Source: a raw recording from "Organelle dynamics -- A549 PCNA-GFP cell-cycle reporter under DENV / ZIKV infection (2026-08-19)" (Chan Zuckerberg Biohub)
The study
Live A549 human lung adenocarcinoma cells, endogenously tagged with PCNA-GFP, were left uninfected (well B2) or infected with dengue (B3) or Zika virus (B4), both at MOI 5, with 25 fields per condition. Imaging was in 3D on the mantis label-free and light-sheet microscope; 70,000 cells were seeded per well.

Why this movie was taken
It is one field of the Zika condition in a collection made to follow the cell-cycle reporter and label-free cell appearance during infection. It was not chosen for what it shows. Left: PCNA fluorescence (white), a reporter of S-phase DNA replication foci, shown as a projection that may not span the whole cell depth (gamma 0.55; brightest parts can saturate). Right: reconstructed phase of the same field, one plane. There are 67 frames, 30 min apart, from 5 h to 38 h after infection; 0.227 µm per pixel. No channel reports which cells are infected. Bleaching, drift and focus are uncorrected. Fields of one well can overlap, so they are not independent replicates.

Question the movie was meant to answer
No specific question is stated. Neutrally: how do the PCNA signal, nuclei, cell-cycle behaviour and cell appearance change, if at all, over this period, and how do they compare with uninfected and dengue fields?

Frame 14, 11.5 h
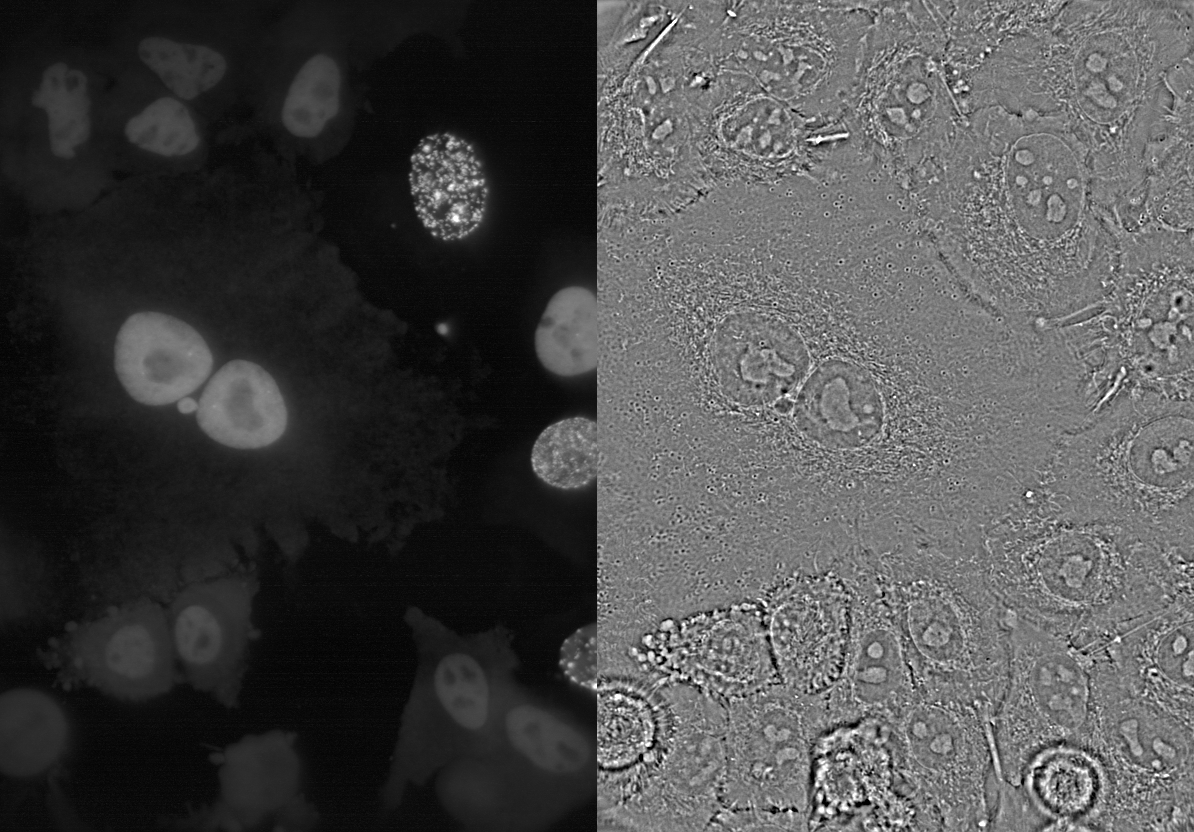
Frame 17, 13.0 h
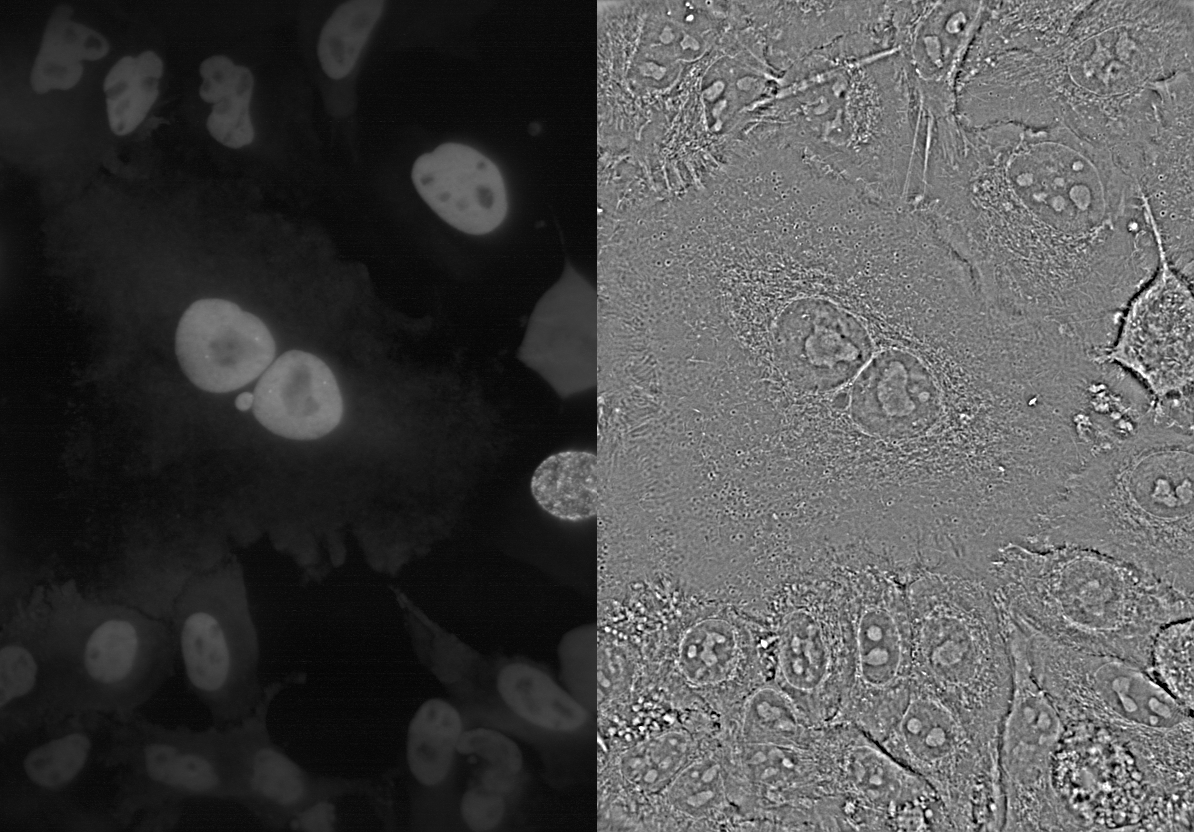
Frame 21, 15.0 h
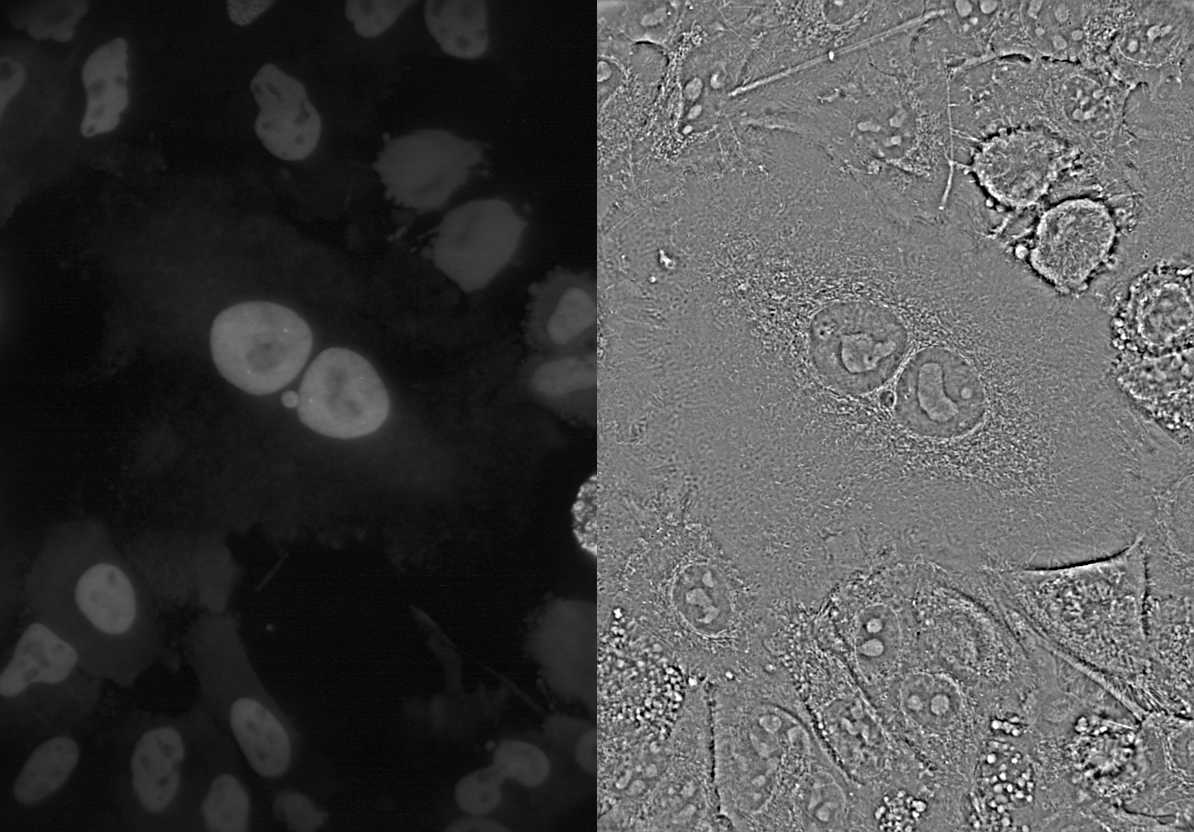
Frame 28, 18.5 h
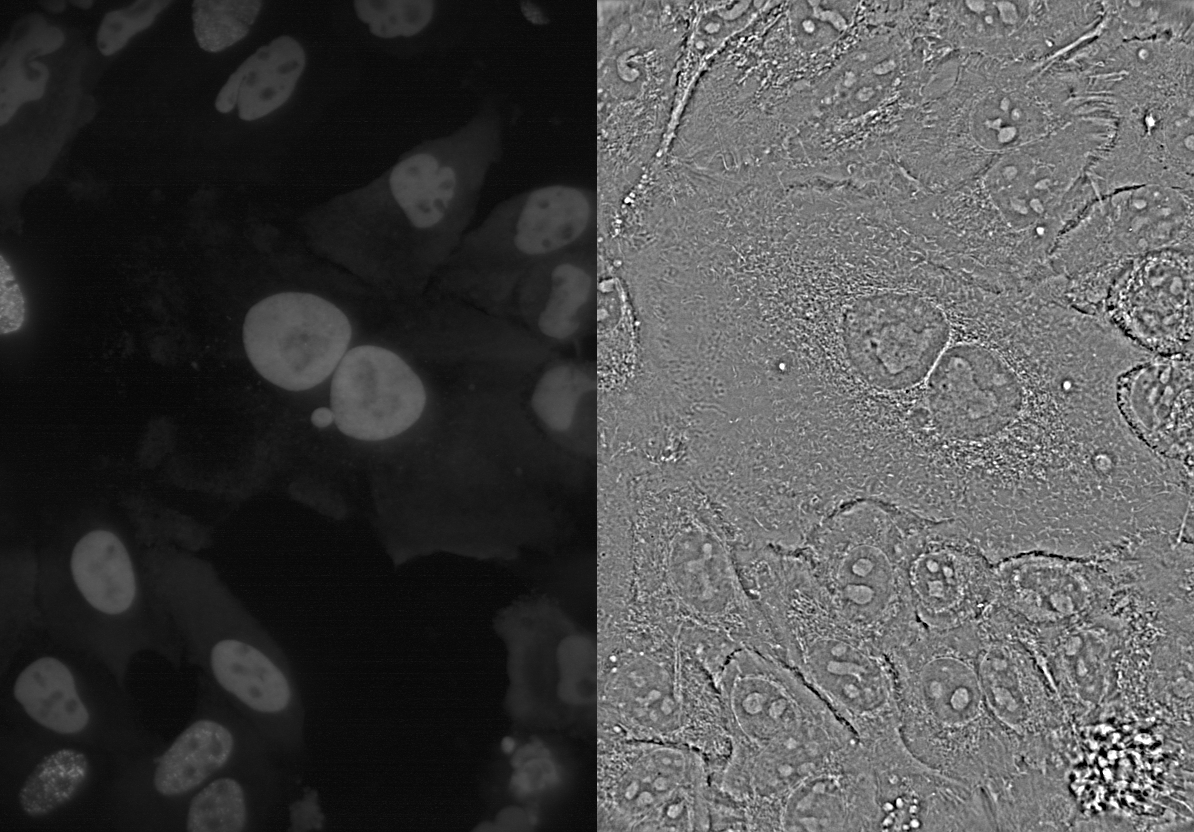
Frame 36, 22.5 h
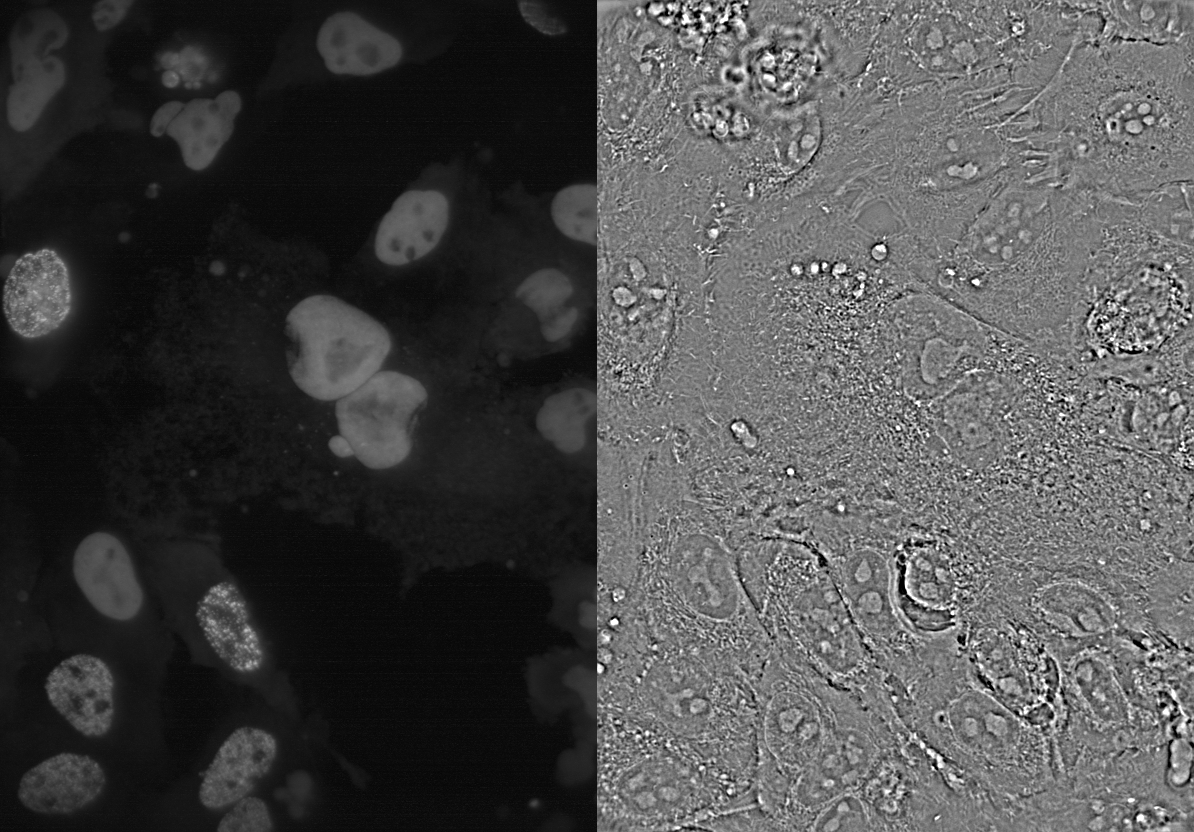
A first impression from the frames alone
Probable sisters diverge: one replicates and dies, the other never replicates and survives. Two nuclei that re-form side by side at 11.5 h can be followed with some gaps. One gains dense PCNA foci at 22-22.5 h, after about 11 h in G1, and the cell collapses by 30.5 h. The other stays diffuse, becomes rod-shaped and is intact at 38 h, about 27 h after division. Nearby daughters began S phase after only 6-7 h. Cells sharing a mother and a neighbourhood thus differ in both G1 fate and survival. In other work, inherited p21 or DNA damage can set such a choice. Unequal infection is an alternative. Whether replicating makes a cell more vulnerable here is a guess from one pair.

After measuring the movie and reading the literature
Sister cells split: one replicates, one does not
In a dish exposed to Zika virus, one pair of sister cells parted ways: one began copying its DNA about 11 hours after division and died 8 hours later, while the other showed no copying and was alive at the end; one of two uninfected pairs differed in replication timing by over 12 hours, so the split itself needs no virus, and the cause of the death is untested.

What cannot be said comes first: there is no infection, p21 or damage marker, and death rates by cycle state and condition were not measured. The claim that replicating makes a cell vulnerable is therefore untested, and what evidence there is leans against it.

The observation itself holds, for one pair. The lower-left mother finishes replicating, rounds up and is caught as two attached halves at 11.0 h; two nuclei re-form at 11.5 h. I followed both in consecutive frames, so they are sisters. The right daughter stays diffuse until 22.0 h, fills with PCNA foci at 22.5 h (focus index 0.06 to 0.33), loses the dense foci at about 28 h and collapses at 30.5 h, with apoptosis-like blebbing also visible in phase. The left daughter never forms foci (index 0.04-0.06), becomes rod-shaped and is intact at 38 h, 27 h after division. Neighbouring daughters began S only 6-6.5 h after division.

The difference in G1 does not need the virus. Of four pairs scored, two differ by more than 10 h, and one of these is uninfected: in B_2_0053, sisters born at 13 h began S at 23.5-24 h and 36-36.5 h, and both lived to 38 h. A pair in Zika field B_4_0138 was about 3.5 h apart. An uninfected pair in B_2_0003 started together, but may be one binucleate cell. Against this reading, the focal survivor waited longer than any scored uninfected sister (27 h, censored, against 23 h), and only the focal pair, 1 of 4, had a death. My pair search was incomplete.

Replication does not mark the cells that die. Of four deaths with an earlier state visible, two were in or past S and two were diffuse in every frame viewed; a nucleus with foci for about 17 h survived. Edge deaths could not be classified.

The literature covers the G1 split. In RPE1 cells 14% of divisions give one arrested and one cycling sister, tied to inherited damage and p21 (PMC5364389). In A549 cells with the same type of reporter, about 21% enter p21-dependent quiescence, and losing p21 raises spontaneous death in no single phase (PMC11876327). Applying p21 here is inference. The record reports no results, and no paper pairing sister fate with flavivirus infection was found.

The dying sister lost its foci 2-2.5 h before collapse, after about 6 h; one other nucleus had an 8 h S phase, so early termination is only suggested. Overall: a clean example of known sister variation plus one death of unknown cause.

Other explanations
(a) Replicating makes a cell in a Zika-exposed well more vulnerable. FOR: B died 8 h after S onset; death discordance was seen in 1 of 4 scored pairs, in a Zika field, and in 0 of 2 uninfected pairs. AGAINST: deaths 2 replicating to 2 not; at least one replicating nucleus survived; both sisters that entered S in B_4_0138 were still tracked at the end. The needed test, death rate per hour at risk in each state and condition, was not run. About 7-10%. 
(b) p21 arrest protected A. FOR: p21 loss raises spontaneous death in A549. AGAINST: those deaths were not restricted to one phase, and p21 is not seen here. About 15% as a contributor. 
(c) Unequal infection between sisters. FOR: many cells die in these Zika fields. AGAINST: untestable without a marker, and not needed for the G1 difference. About 30% as a contributor to the death. 
(d) Tracking error: excluded by consecutive frames. 
(e) A replicated between frames or outside the projection: very unlikely. S lasts many hours, and A's area and PCNA stay about flat.

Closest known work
Nearest: PMC5364389 (opened): RPE1 with mRuby-PCNA and p21-GFP. In 64 sister pairs, 70% both cycle, 16% both arrest and 14% one arrests while the other cycles; inherited DNA damage and p21 explain much of it. Same sister discordance. Differs: cell type, no virus, death not paired with fate in the passages read. 
PMC11876327 (opened): A549 with endogenously tagged PCNA; about 21% enter p21-dependent quiescence after mitosis; p21 depletion or knockout raises spontaneous death, not confined to one phase. Same cell line, reporter type and fate choice. Differs: no virus, and no sister-pair scoring in the passages read. 
LEFT AS NEW: only one example in a Zika-exposed well, with a death of unknown cause; no new principle. 
PMC5464964 (abstract seen, not opened): endogenous PCNA as a reporter that also marks quiescence. PMC6039982 (abstract seen, not opened): A549 pedigrees under a marine toxin; no PCNA, no virus. 
No paper linking flavivirus infection, sister-cell fate and death was found.

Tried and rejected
Automatic birth-pair detection was unreliable: it mixed neighbours, missed the focal pair because A inherited its mother's track, and broke on overlaps. It was used only to point to candidates. An earlier batch gave no output and was rerun in parts. Integrated PCNA as a DNA-content or quiescence measure was rejected: bleaching is uncorrected and segmentation splits distort it. The uninfected upper sister's automatic area and total are jumpy and its early index reaches 0.10, so its S onset rests on the images plus the jump to 0.27. The B_2_0003 pair is weak evidence of concordance: its nuclei stay touching and could share one cell. In B_4_0138 the later sister's onset (frame 42) is from the automatic index only. No death rate per condition was measured; the dengue movie was not opened.

